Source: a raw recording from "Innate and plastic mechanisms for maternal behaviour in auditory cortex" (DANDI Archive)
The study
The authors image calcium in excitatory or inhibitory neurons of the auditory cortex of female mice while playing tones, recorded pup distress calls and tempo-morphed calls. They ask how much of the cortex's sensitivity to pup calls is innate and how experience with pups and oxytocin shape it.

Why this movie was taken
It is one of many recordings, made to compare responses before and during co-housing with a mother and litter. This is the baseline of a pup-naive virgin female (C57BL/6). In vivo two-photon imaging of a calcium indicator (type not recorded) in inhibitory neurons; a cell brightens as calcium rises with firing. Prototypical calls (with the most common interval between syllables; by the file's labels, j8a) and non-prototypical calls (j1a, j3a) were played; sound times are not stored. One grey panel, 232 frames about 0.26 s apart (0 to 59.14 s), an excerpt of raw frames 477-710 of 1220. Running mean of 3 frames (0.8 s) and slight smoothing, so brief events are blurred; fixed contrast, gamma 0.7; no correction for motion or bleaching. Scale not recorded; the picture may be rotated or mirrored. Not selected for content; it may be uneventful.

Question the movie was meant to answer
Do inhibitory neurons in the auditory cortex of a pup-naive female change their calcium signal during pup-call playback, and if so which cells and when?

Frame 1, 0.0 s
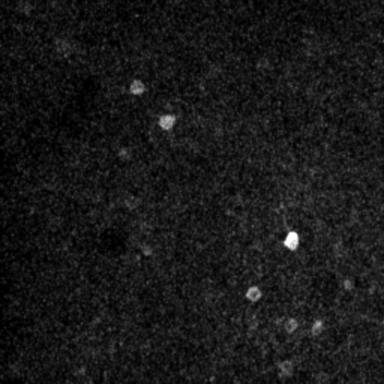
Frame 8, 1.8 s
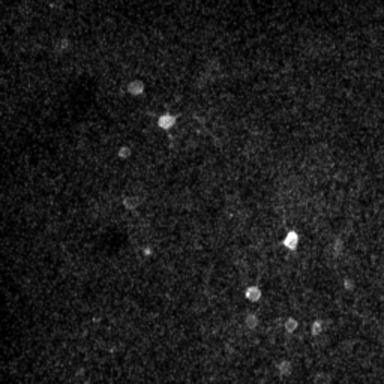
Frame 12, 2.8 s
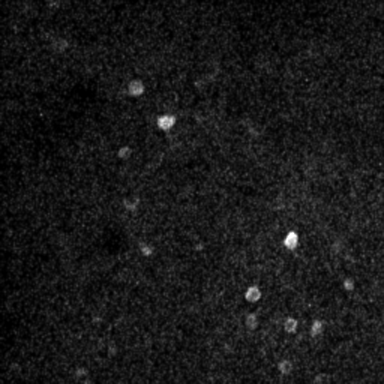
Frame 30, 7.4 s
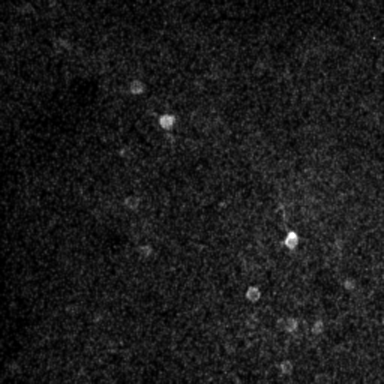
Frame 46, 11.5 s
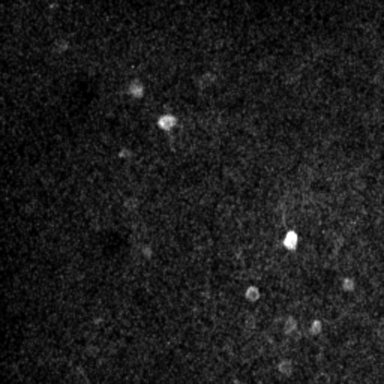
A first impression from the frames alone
Two interleaved series of neuropil rises, each spaced about 10 s apart. The notes list twelve neuropil peaks. Taken alternately they form two series: 1.8, 11.8, 21.0, 32.0, 42.2, 53.0 s (mean spacing about 10.2 s) and 7.7, 17.4, 27.6, 38.9, 47.4, 57.6 s (mean about 10.0 s). The notes tie only the first series to a regular cycle. The second follows each first-series peak by 4.6-6.9 s and is not explained. It could be a second sound in each trial, a delayed rebound of the network after an evoked response, or a slow spontaneous rhythm near 0.2 Hz that the sounds partly entrain. Caution: events about 5 s apart with few gaps will interleave partly by chance, and the peaks were picked by eye and measurement without a preset threshold.

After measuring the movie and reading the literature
One call-timed glow; in-between rises remain unexplained
In a mouse that had never met pups, the background glow of auditory cortex rose near the same point of a ten-second cycle, probably set by the sound playback, while the extra rises in between kept regular time in this one clip but not convincingly in other recordings.

Sound times, a silent control and the full 1220-frame recording were not available, so neither the cause of the regular rises nor the origin of the rises between them could be tested directly.

The glow across this pup-naive female's auditory cortex does rise at the twelve listed times. It does so without image registration as well, except for the weak 27.6 s event. That event is as small as several unlisted bumps, and the 53.0 s event overlaps a probable focus shift.

The strongest claim I keep concerns the first series. Counted from the start of each raw recording, a rise falls at phase 3-9 of a 40-frame, 10.24 s cycle in 5 of 6 cycles here and in 17 of 20 cycles of four other movies, from three mice in all; the fifth other movie, NV28, has it in only 2 of 6. The period was chosen on the main movie, but the other five together also peak at 40.25 frames (p=0.001 at 40). A free-running rhythm would not follow the frame counter. Playback is the likely cause, by inference. The window test alone was not significant in NV106 (p=0.08).

The second series is less clear than I first wrote. In this clip 5 of 5 events above a preset threshold lie within 8 frames of the cycle, where a null with a minimum gap expects 1.6 (p=0.002), but the window came from the same events, and choosing one of two bumps per cycle would give p=0.16. In two other recordings of this mouse, 6 of 17 late events fall there, expected 5.1 (p=0.38); in a wider window 10 of 17, expected 7.0 (p=0.08-0.11). Adding the main clip gives 15 of 22 (p=0.002), which is not independent. Other mice give 4 of 13, as chance predicts. The cycle-average test found no bump, but it missed most injected bumps of realistic size and jitter, so it does not count against one.

My reading is one playback-timed rise per cycle plus spontaneous events between, with this clip's regularity partly chance (about 0.65). A loosely timed second event in this mouse remains possible (about 0.2). A brief quiet period alone does not account for the clustering. The 3-frame averaging and registration did not make these rises; the short excerpt may have made them look regular.

The nearest paper I opened, PMC9722264, describes evoked and spontaneous slow waves sharing a refractory period of about 2 s. Only the possible 5-7 s concentration would be new, and it is unproven. The source paper could not be opened.

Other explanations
1. Loosely timed second network event (rebound or phase-reset slow rhythm) about 5-7 s after the first, in this mouse: about 0.2. For: 5 of 5 in this clip, 15 of 22 over three NV47 recordings (p=0.002); spectral peak at 19.5-20 frames in the main movie, above that at 40. Against: sisters alone p=0.38 (main window) or 0.08 (wide window); autocorrelation at lag 20 frames is -0.11 in the main movie; other mice 4 of 13.
2. Spontaneous events delayed only by a short quiet period after the evoked one: about 0.08 as the full cause. For: refractory period of about 2 s published for slow waves (PMC9722264). Against: a null with a 6-frame (1.5 s) minimum gap still expects only 1.6 of 5.
3. Second sound in each trial: about 0.05. For: nothing direct; the sisters played other stimuli, so they cannot exclude it. Against: late phases spread over 7 frames. The sound log is missing.
4. Imaging artefact: about 0.02. For: 53.0 s overlaps a probable focus shift. Against: trace versus shift speed r=-0.09; present without registration.
Movement or arousal could drive late events under any reading; behaviour was not recorded.

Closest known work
Nearest: PMC9722264 (opened at passages). Mouse cortex calcium: sensory-evoked and spontaneous slow waves mix in one signal, with a refractory period of about 2 s. Differs: anaesthesia or sedation, visual and somatosensory stimuli. Left as new: only a possible concentration of late events 5-7 s after the evoked one in one mouse, unproven.
PMC5043382 (opened at passages): auditory off-responses after 7 s tones, and after 1 s tones only with preceding conditioning stimuli. Same: a second sound-related response. Differs: locked to sound offset.
PMC12953763 (opened at passages): omission responses timed to expected sounds. Differs: fast sequences, area TeA, fixed timing.
PMC13326863 (opened at passages): spontaneous and sound-evoked whisking modulate some auditory cortex neurons. Same: a possible source of between-sound events. Differs: movement measured, single cells.
PMC7728401 (abstract only): model separating evoked from spontaneous calcium activity, in zebrafish tectum and mouse visual cortex.
PMC8387235 (opened at passages): pup-call playback with electrophysiology; no trial interval in the passages returned.

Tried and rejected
Rolling-window test for a preferred late phase: p=0.28 main, 0.30 pooled NV47. Rejected as evidence of absence, since injected 0.12 bumps with the main clip's jitter were found in 0/30 (15981051), 2/30 (15981055), 12/30 (both), 17/30 (NV106) and 8/30 (NV33) runs; NV106's p=0.0002 at phase 12 is the tail of its evoked rise. Rayleigh test on all main-movie peaks: not significant. Spatial maps: evoked and late maps are weakly correlated alike (A-A 0.13, B-B 0.10, A-B 0.16), so they neither separate the two series nor exclude noise in the maps; my earlier statement that the rises are patchy is not established. Cell traces: several follow both series, no separation. Evoked and late amplitudes: r=-0.31, n=6, uninformative. Lag-120 autocorrelation of 0.49: not pursued, too few cycles.
Processing: a 3-frame running mean blurs 0.8 s and cannot itself create events 4-7 s apart; registration did not create them. The excerpt (about 6 of 30 cycles) can make chance timing look regular.

